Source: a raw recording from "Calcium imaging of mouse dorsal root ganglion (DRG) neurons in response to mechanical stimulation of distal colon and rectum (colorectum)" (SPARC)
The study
The authors remove the mouse colorectum with its spinal nerves and attached ganglia (T12 to S1), keep them in Krebs solution at 32–34°C, and image whole ganglia while applying distension, mucosal shear or chemicals to the colorectum, to characterize colorectal afferents and locate them among the ganglia.

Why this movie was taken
It is one of many routine recordings and was not chosen for what it shows. T13 ganglion, male mouse, 13.5 weeks, saline group; VGLUT2 sensory neurons express GCaMP6f (brighter when calcium rises). The stimulus, read from the file name, is probably graded distension (steps from 15 to 60 mmHg); onset times are not recorded. Only a small share of a ganglion's neurons serve the colon. Widefield. Top: fluorescence as deposited, reduced in size. Bottom: same field, aligned, each spot's rise over its baseline relative to its surroundings (black none, white 5%), lightly smoothed; it hides field-wide changes, and focus shifts, movement or debris can light it up. Rings or crescents there when tissue shifts are probably dust. 180 frames, one in 10 of 1800 kept, so brief events can be missed; no time stamps (complete recordings of this series last about 30–35 s). Scale not recorded.

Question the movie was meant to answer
Do any neurons in this ganglion change their calcium signal during the recording and, if so, which, when and for how long?

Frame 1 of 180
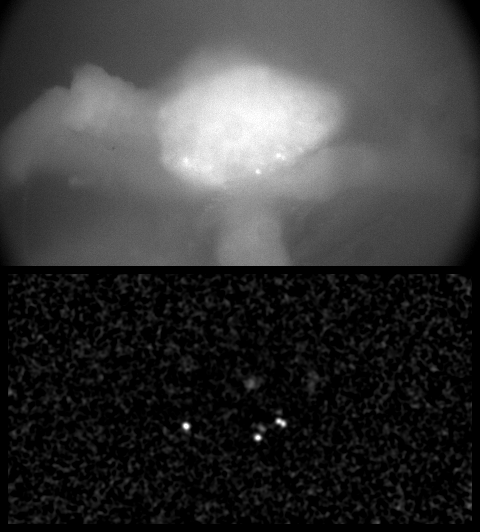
The T13 ganglion holds the cell bodies of sensory neurons, each with one axon that splits into a branch toward the periphery and a branch toward the spinal cord. In colonic afferents, stretch of the gut wall is known to open mechanically gated channels in the endings. The resulting spikes travel up the nerve and invade the soma, where voltage-gated channels admit calcium and GCaMP6f brightens. In lumbosacral ganglia filmed at 100 frames per second, GCaMP6f separates single spikes up to about 4 Hz, and faster firing merges into a raised level (PMC6513768). With one frame in ten kept here, the signal mostly reports spike trains. Graded distension, the probable stimulus, would test which few cells serve the colon and at what pressure they are recruited.

The ganglion body glows diffusely between its attached nerve trunks, as expected from resting indicator in many overlapping neurons, including cells out of focus. A few neurons already appear to hold raised calcium: one near the lower margin on one side, and on the other a single cell and a touching pair, each a compact, soma-like spot that is also bright in the raw fluorescence. Fainter, broader patches deeper in the ganglion may be weakly active or out-of-focus cells. With no onset time, this could be ongoing spontaneous firing, an early stimulus response, or bright cells that later bleach; only their time course can separate these.

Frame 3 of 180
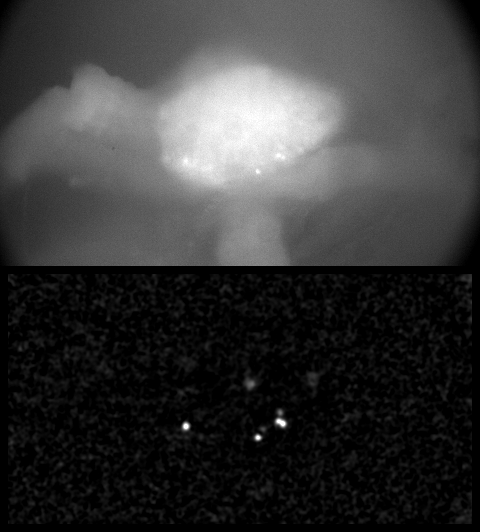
Neurons in this small cluster are changing their calcium independently. The cell just above the touching pair brightens step by step from a faint trace, and the pair strengthens too, mostly in the member nearer the ganglion edge. Meanwhile the faint cell beside the single bright neuron fades. Opposite changes between close neighbours are hard to explain by a focus shift, so they favour real differences in firing: calcium is probably entering the rising cells with new spikes, while the fading one has slowed or stopped and is clearing its load. The rise next to the pair is still small, though, and could include some of the pair's scattered light.

The single bright neuron and the one on the opposite side stay high. If the recording ran its usual length, this interval is only about 0.4 s, so a plateau this short cannot yet separate sustained firing from slow calcium clearance. The two deeper, blurred patches show no clear change, and nothing ties any of these cells to distension yet.

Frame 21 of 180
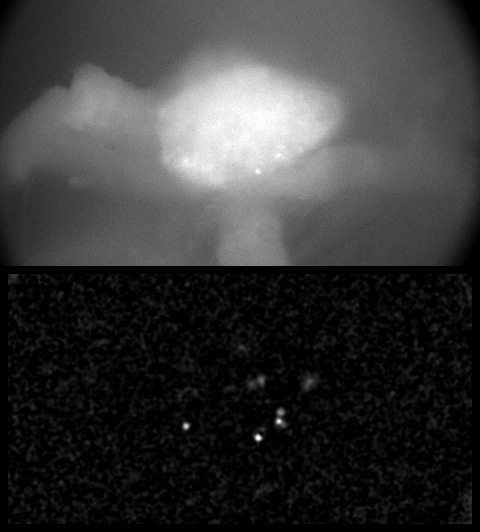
The active neurons are now diverging, which points to cell-by-cell changes in firing rather than shared bleaching or a focus change. In the touching pair, the member nearer the ganglion edge loses most of its calcium signal, and its partner falls less. The neuron on the opposite side also fades steadily, while the single bright neuron stays high. The two fading cells have probably slowed or stopped firing, with pumps and mitochondria clearing their load. If the recording ran its usual length, this took about 3 s, long for GCaMP6f's own decay, so calcium clearance or tapering spikes probably sets the pace.

The cell above the pair strengthens early and stays raised as the pair dims, so scattered light from the pair no longer explains it. Deeper in the ganglion, the central patch gains a second neighbouring spot, and the patch toward the far edge fades, then returns brighter. These may be out-of-focus neurons taking up calcium, though blur and slight movement make this uncertain. Such staggered timing does not reveal a common distension step.

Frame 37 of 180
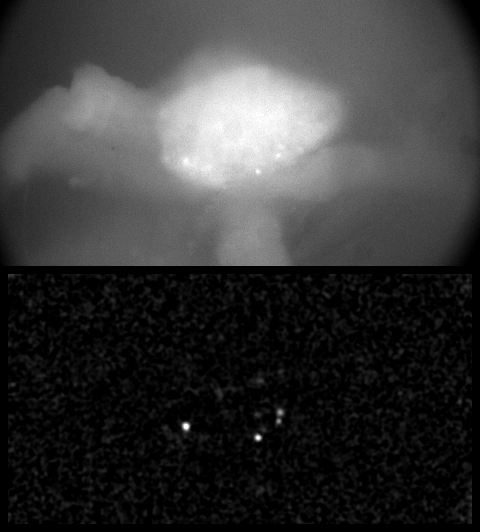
The neuron on the opposite side has entered a second round of calcium entry, which makes bleaching an unlikely cause of its earlier fade. It keeps dimming at first, then climbs within roughly half a second (if the recording ran its usual length) to well above its previous level, and brightens in the raw fluorescence too. A rise this much faster than its fall fits a fresh burst of spikes following slow clearance.

The cell above the pair also cycles, fading almost to background and then climbing back to about its earlier level, starting shortly after that neuron. At nearly the same moment a third, weaker soma deeper in from the single bright neuron begins to brighten. The surviving pair member holds its calcium, then loses much of it as its neighbour recovers, so those two are probably driven separately. The single bright neuron stays high, suggesting continued firing.

The deeper patches fade, the far-edge one first and the central one more gradually. Three onsets in separate cells within about half a second could reflect shared input, but chance overlap of spontaneous bursts would also explain them, and the pair member's opposite change argues against a ganglion-wide drive.

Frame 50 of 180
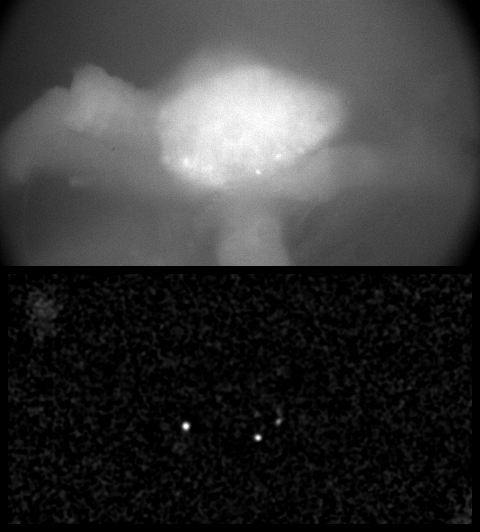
The small cluster keeps exchanging activity while the two strongest neurons hold their calcium. The cell above the pair loses its recovered signal over roughly 1.5 s (if the recording ran its usual length), and its spot disappears from the raw fluorescence. This decay is probably indicator and calcium clearing after a brief burst. The surviving pair member first sinks close to background, then partly brightens again while that neighbour is still falling. The order is reversed from the previous interval, which supports separate drive to the two cells, although their blur overlaps.

The neuron on the opposite side stays high for about 2 s after its second rise, as does the single bright neuron. Such plateaus outlast GCaMP6f's usual decay after a short burst, so repeated spiking probably sustains them. The weaker soma deeper in from the single bright neuron strengthens gradually, peaks late and then begins to dim, a slower course than its neighbours. The central and far-edge patches fade out.

The diffuse patch drifting in outside the ganglion is probably floating debris, not a neuron. No new cells join together, so a distension step remains unidentified.

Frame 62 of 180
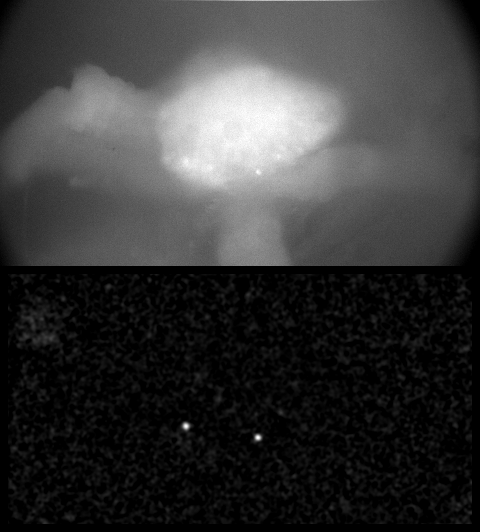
The small cluster has now fallen nearly quiet, leaving sustained activity in only the single bright neuron and the one on the opposite side. The surviving pair member loses its partial recovery within about 1 to 1.5 s (if the recording ran its usual length) and does not rise again in this interval. A faint spot remains there in the raw fluorescence, so the soma is probably still in focus and has simply cleared its calcium back to baseline after a brief burst. The faint cell deeper in from the single bright neuron also fades.

Both strong neurons stay high for another 2 s or so, which strengthens the case for continued spiking, although the signal map saturates at 5% and could hide changes in rate. A weak broad patch appears as the cluster goes silent, then dims. It lies well to one side of the central patch seen at the start, so it is probably a different out-of-focus neuron with a small calcium entry, but it barely exceeds the background. The activity is narrowing to fewer cells, so no recruitment by a pressure step is evident.

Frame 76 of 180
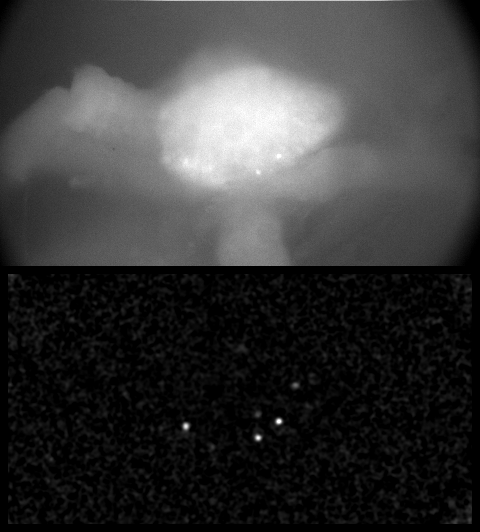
A new wave of calcium entry reverses the narrowing, and several neurons brighten in sequence on one side of the ganglion. After about 1 s of continued quiet (if the recording ran its usual length), a cell deeper in brightens, peaks within roughly 0.5 s and begins to fade. As it peaks, the surviving member of the early pair starts a new rise, and over the next second it reaches the brightness of the sustained cells. The weak soma deeper in from the single bright neuron, which also fired earlier, comes up last and stays faint. Two of these neurons are therefore returning rather than being recruited for the first time.

The pair member also brightens in place in the raw fluorescence while the sustained neuron beside it holds steady, so new spiking is likelier than movement. Its graded climb probably reflects summed spikes in a train, whereas the deeper cell fired more briefly or is blurred by depth. The strong neuron across the ganglion dims slightly, so the increase is not shared.

This is a close clustering of onsets. A distension step recruiting afferents of different thresholds could produce it, but so could coincident spontaneous bursts, which the cells' earlier episodes make plausible.

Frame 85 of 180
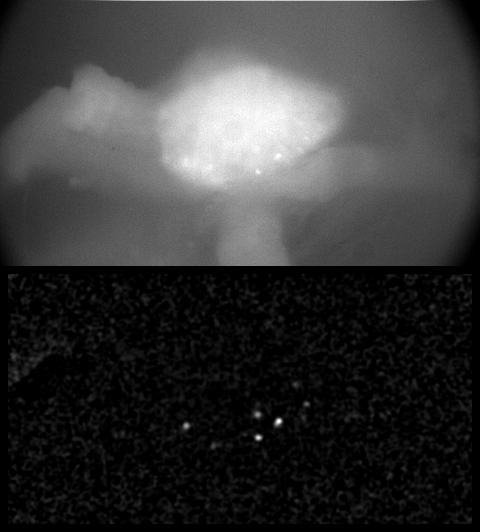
Recruitment is still spreading, but now as a turnover: some neurons take up calcium while earlier ones clear theirs. The weak soma deeper in from the single bright neuron climbs over about 1.5 s (if the recording ran its usual length) to a clear spot. Another neuron, nearer the ganglion edge, strengthens from a faint trace and stays weak. The deeper cell that opened this wave keeps fading, as expected when a short burst ends and pumps remove calcium. The neuron across the ganglion also dims gradually, so its firing has probably slowed, while the two brightest marginal neurons stay high.

The brightest of these, the returning pair member, becomes elongated through this interval, in the raw fluorescence too. A paired bright and dark edge along the attached tissue signals slight movement late on, but the ganglion itself shifts by only a small fraction of a soma's width, too little to draw out one cell. A second soma touching the first and starting to load calcium fits better, though the two are not resolved.

Onsets spread over a few seconds could fit afferents recruited by a pressure step, although the simultaneous fading elsewhere argues against a uniform drive, and spontaneous firing remains possible.

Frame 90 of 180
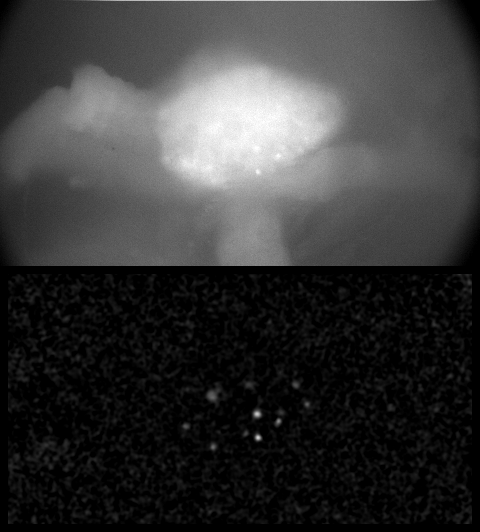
The ganglion is recruiting more neurons within about 1 s (if the recording ran its usual length), even as two strong cells lose calcium. The neuron just deeper than the two marginal bright cells climbs steadily to match the stronger of them, and its soma now stands out in the raw fluorescence, so it is probably firing a spike train. A small cell on the lower margin, between this group and the neuron across the ganglion, brightens early and then holds.

Two broad patches deeper in appear almost together midway and persist, the larger one still rising. They are probably neurons below the focal plane, their light spread by depth. The edge signal in the attached tissue recedes as they grow, so that movement alone is a poor explanation, though a focus shift could contribute.

The formerly brightest marginal neuron fades quickly, in the raw fluorescence too, while its marginal neighbour stays high; the neuron across the ganglion keeps dimming. Such clustered onsets strengthen the case for a shared input such as a distension step, but the opposing declines keep spontaneous firing possible.

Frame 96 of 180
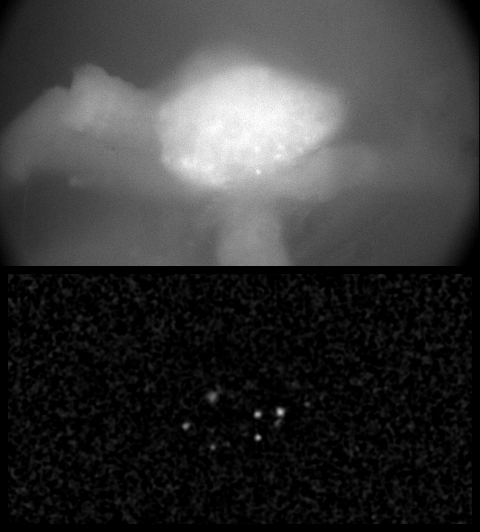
The wave is turning over again: one neuron fires strongly as several recent recruits clear calcium. The cell just deeper than the fading marginal neuron climbs from a faint spot to among the brightest within about 0.6 s (if the recording ran its usual length), then levels off. It sits where the cell above the early pair was, so this is probably that neuron in another burst rather than a new recruit. Its soma also emerges in the raw fluorescence while its neighbour keeps fading, so scattered light or a focus shift explains this poorly; voltage-gated calcium entry during a spike train is likelier.

The neuron across the ganglion reverses its decline and brightens gradually, which suggests renewed, slower spiking. The small lower-margin cell peaks early and then decays, as after a brief burst. The smaller deep patch and the cell near the far edge also fade, while the larger patch persists. The two strongest neurons of the last interval dim only modestly.

These short, staggered responses could be rapidly adapting afferents answering a distension step, but most neurons here are not colonic, and spontaneous bursts, which would recur in the same cell in this way, would look similar.

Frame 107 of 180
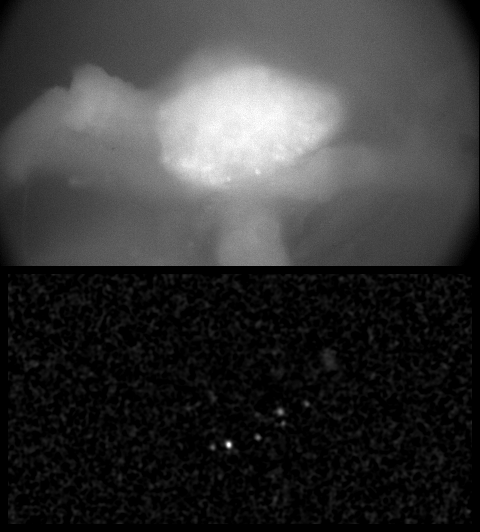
Activity has shifted to a single neuron on the lower margin, while most of the recent recruits clear their calcium. Its spot, at most faint before, climbs over roughly 1.5 s (if the recording ran its usual length) to become the brightest, then stays high. Its soma also appears as a sharp point in the raw fluorescence, so a strong spike train driving voltage-gated calcium entry is likely. The small lower-margin cell active earlier lies a little farther along the margin and brightens weakly again at the same time, so these are two neurons.

The neuron deeper than the marginal pair fades nearly to background, its long-active marginal neighbour dims steadily, and the large deep patch persists before fading too. The last interval's strong cell weakens overall, with a brief partial recovery. Beside the fading marginal cell, a small adjacent spot emerges and outlasts it; it occupies the place of the edge-side member of the early pair, which is probably firing again. The cell near the far edge brightens slightly.

The broad haze at the ganglion's far edge has no soma-like core but stays in one place for a second or more, so it could be a deep, out-of-focus cell as well as debris or movement. One strong late onset amid widespread clearance could be a higher-threshold afferent or a spontaneous burst; it does not mark a shared distension step.

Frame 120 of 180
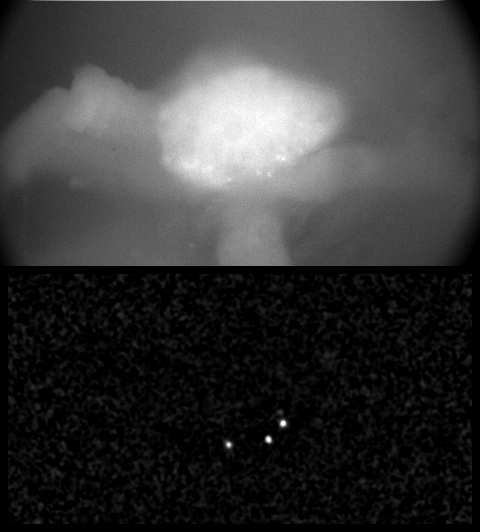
Two neurons at the ganglion's margin load calcium one after the other, while the remaining weak cells clear theirs. The edge-side member of the early pair climbs steadily for about 1.5 to 2 s (if the recording ran its usual length), then stays at the top of the map, as expected from spikes summing in a sustained train. It fired at the start and cleared its load, so this is a second episode; its former partner stays near background. Another neuron, close to the long-active marginal cell, shows only faint signal late in the interval, then jumps to full brightness within about 0.5 s, probably as its firing accelerates.

The long-active marginal neuron fades out of the map, but its raw fluorescence has dropped only part of the way and its soma stays visible beside this newcomer. They are therefore two cells, and the older one probably still holds some calcium that the map has absorbed into a drifting baseline. The strong lower-margin neuron stays high, dimming slightly at the end, while its weak neighbour and the cell near the far edge fade.

These staggered onsets could reflect afferents with different thresholds or adaptation, or independent spontaneous bursts.

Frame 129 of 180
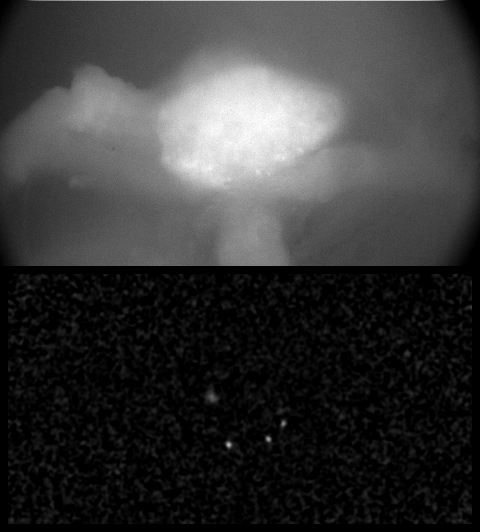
The active neurons at the margin are now clearing calcium together, which suggests their spike trains have slowed or stopped. The edge-side member of the early pair declines first, and the one that had jumped to full brightness follows. Both lose much of their signal over about 1 to 1.5 s (if the recording ran its usual length). GCaMP6f can follow single spikes at 4 Hz in such somas (PMC6513768), so this fall is slower than the indicator alone, and calcium clearance or tapering spikes probably sets the pace. The lower-margin neuron falls more gradually and ends as the brightest, perhaps still firing at a lower rate.

Meanwhile, the large patch deeper in the ganglion that had glowed during the mid-recording wave returns, grows for roughly 0.7 s, then levels off and dims slightly. It is probably an out-of-focus neuron entering another burst as the marginal cells quieten. Resting somas look much the same at the margin throughout, so a focus change is unlikely to explain both trends.

The overlapping declines could mark adaptation or the end of a distension step, but the staggered order also fits independent bursts ending.

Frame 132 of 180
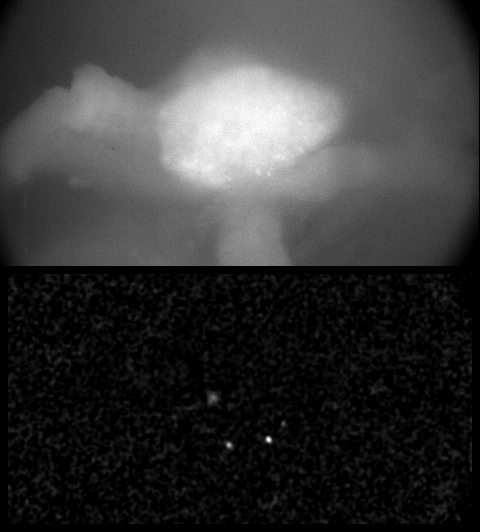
The neuron that had jumped to full brightness has started another round of calcium entry, probably from a fresh spike burst that began before its earlier load had cleared. It brightens over roughly 0.5 s (if the recording ran its usual length) to about three quarters of its earlier peak in the raw fluorescence, and is still rising. The edge-side member of the early pair meanwhile keeps clearing and is now faint, though not yet at baseline. The ganglion has moved slightly, by well under a soma's width, but a shared shift would not readily raise one cell while dimming its neighbour, so their firing has probably diverged.

The lower-margin neuron barely changes, as if low-rate firing were holding it. The deep patch persists, slightly stronger, as an out-of-focus neuron might, although movement could add to it.

This rebound weakens my suggestion that the marginal declines marked the end of a distension step; independent bursting, or separate drive to each afferent, fits better.

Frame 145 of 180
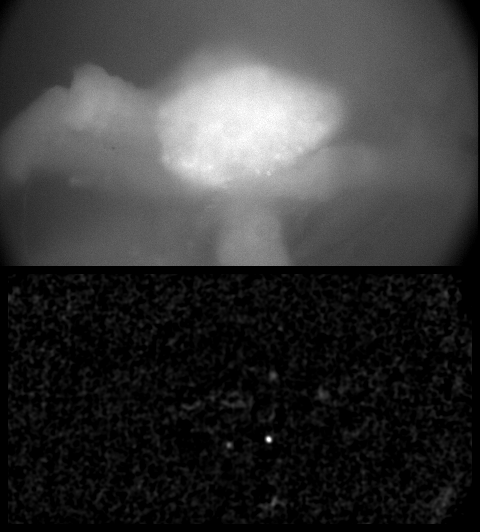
One marginal neuron dominates, but in two rounds: the rebounding cell loses about half its signal over the first second (if the recording ran its usual length), then climbs back to the top of the map within another second and stays there. A fresh burst added to an uncleared load would do this. The lower-margin neuron dims at the same time, recovers only partly and ends weaker. Crescents spread through the ganglion, but the tissue is displaced at least as far during the recovery as during the dip, and the formerly long-active neuron beside the bright cell shows no matching dip and recovery. The pause in the bright cell is therefore probably real slowing of its firing. Its faint neighbour, the edge-side pair member, sinks into the background.

The long-active marginal neuron, no longer visible on the map, still drifts slowly downward in the raw fluorescence.

The deep patch holds for roughly 1 s, then fades as the crescents beside it persist. It could be an out-of-focus neuron ending its burst, though tissue shift makes this less certain. Deeper in from the bright neuron, a weak spot emerges and strengthens slightly, and a fainter patch flickers near the far edge; neither is yet a secure calcium response. With few cells clearly active, no new distension step is apparent.

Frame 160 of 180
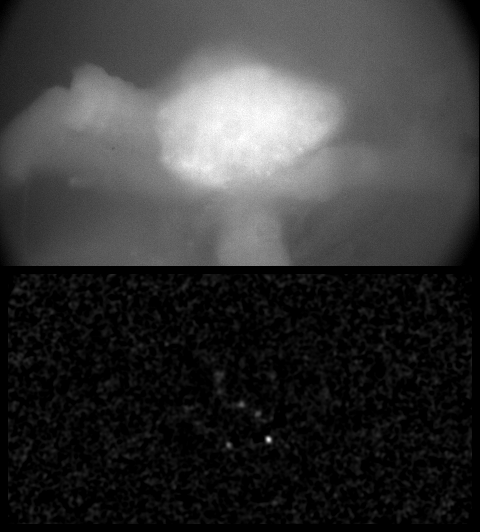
The sustained marginal neuron is probably slowing and then firing faster again, so its calcium is being topped up rather than held at a fixed level. Its signal falls by about half over 1.5 s (if the recording ran its usual length), then recovers in about 1 s to somewhat below its earlier level. The lower-margin neuron strengthens while this cell first dims, which argues against defocus as the whole cause. Both are weak midway, however, so movement may deepen the trough. The neuron that was bright from the start, already lost from the map, finishes its slow decline in the raw fluorescence about now.

The weak spot deeper in from the bright neuron fades, and the patch near the far edge comes and goes; neither behaves like a clear burst. At the end, two small spots stand out deeper in, with a diffuse patch beyond them. The one nearer the margin lies exactly where a soma fired during the mid-recording wave, and it also flickers on once earlier in this interval, so it is probably that neuron taking up calcium again. The other is less certain, because both emerge as nearby movement crescents disappear. No convincing group recruitment by a pressure step follows.

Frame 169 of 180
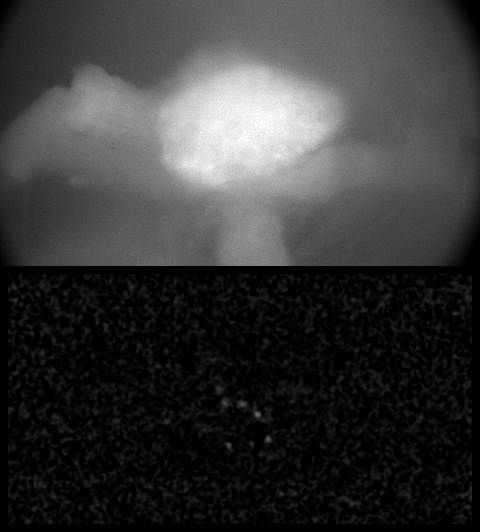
The long-active marginal neuron is now losing its calcium signal, probably because its firing has slowed or stopped. It falls from high on the map to a dim spot, mostly within about 1 s (if the recording ran its usual length), a pace set more by calcium clearance or tapering spikes than by GCaMP6f itself. The lower-margin neuron holds, even strengthening slightly, through the first half of that fall and then dims too. Resting somas stay about as sharp as before, so defocus fits poorly.

The two small spots deeper in persist, and a third stands out beside them from about midway. The one nearest the margin weakens slightly before ending brighter, as a cell taking up calcium would, and its place matches the soma active in the mid-recording wave. Its persistence makes it likelier to be a neuron with modest firing than a brief movement effect; the other two are weaker and could still owe something to tissue position. The diffuse patch beyond them shrinks to a faint spot.

Weak, uneven changes in a few cells do not identify a distension step.

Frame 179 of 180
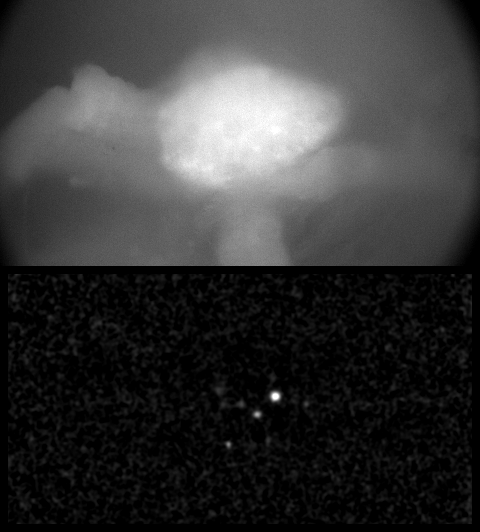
A neuron deeper in the ganglion begins a strong calcium entry just as the recording ends. It lies beyond the small spot that had been brightening nearest the margin, and it climbs from a faint trace to the top of the map within about 1 s (if the recording ran its usual length), with no decay yet. A rise this steep and compact fits a spike train opening voltage-gated calcium channels. The neighbouring small spot rises first, by about half within the opening half second, then holds, and a cell nearer the far edge that was active in the mid-recording wave brightens weakly alongside the strong onset. The other two small spots weaken or stay flat, and resting somas are no sharper or softer than before, so a shared focus shift explains these rises poorly. A hazy patch that briefly precedes the strong onset nearby may be movement.

At the margin, one remaining neuron partly recovers while the other sinks almost to background, so firing still differs from cell to cell.

Across the movie, individual neurons clearly take up and clear calcium, many in episodes of about 2 to 5 s and a few for 10 s or more. Their staggered timing leaves graded recruitment by distension and spontaneous bursting unresolved, and this last response is cut off.

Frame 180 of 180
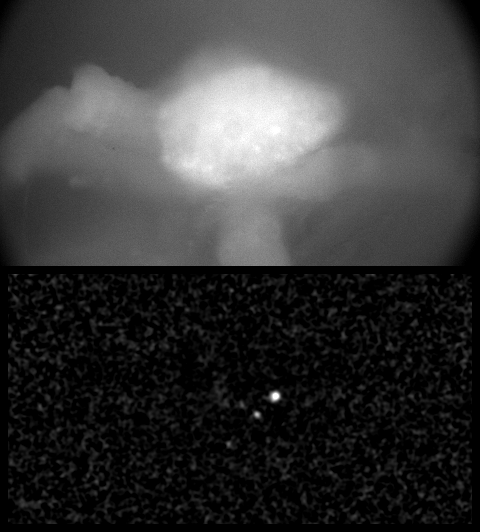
The deeper neuron keeps its calcium high through the last sampled interval, about 0.2 s if the recording ran its usual length, and has not begun to recover. Its spot stays at the top of the map and its soma stands out in the raw fluorescence, as expected if spikes are still arriving or the calcium from the burst has not yet been pumped out. The map saturates, but the raw fluorescence also stays level over these last frames. The smaller neighbouring neuron also holds its moderate level.

The remaining marginal neuron and the faint deeper spots look weaker or unchanged, but the background grain is stronger in this final frame, so these small differences are not secure calcium changes. The recording therefore ends with one neuron strongly active and a neighbour moderately so. The length of this response, and whether distension drove it, cannot be determined.

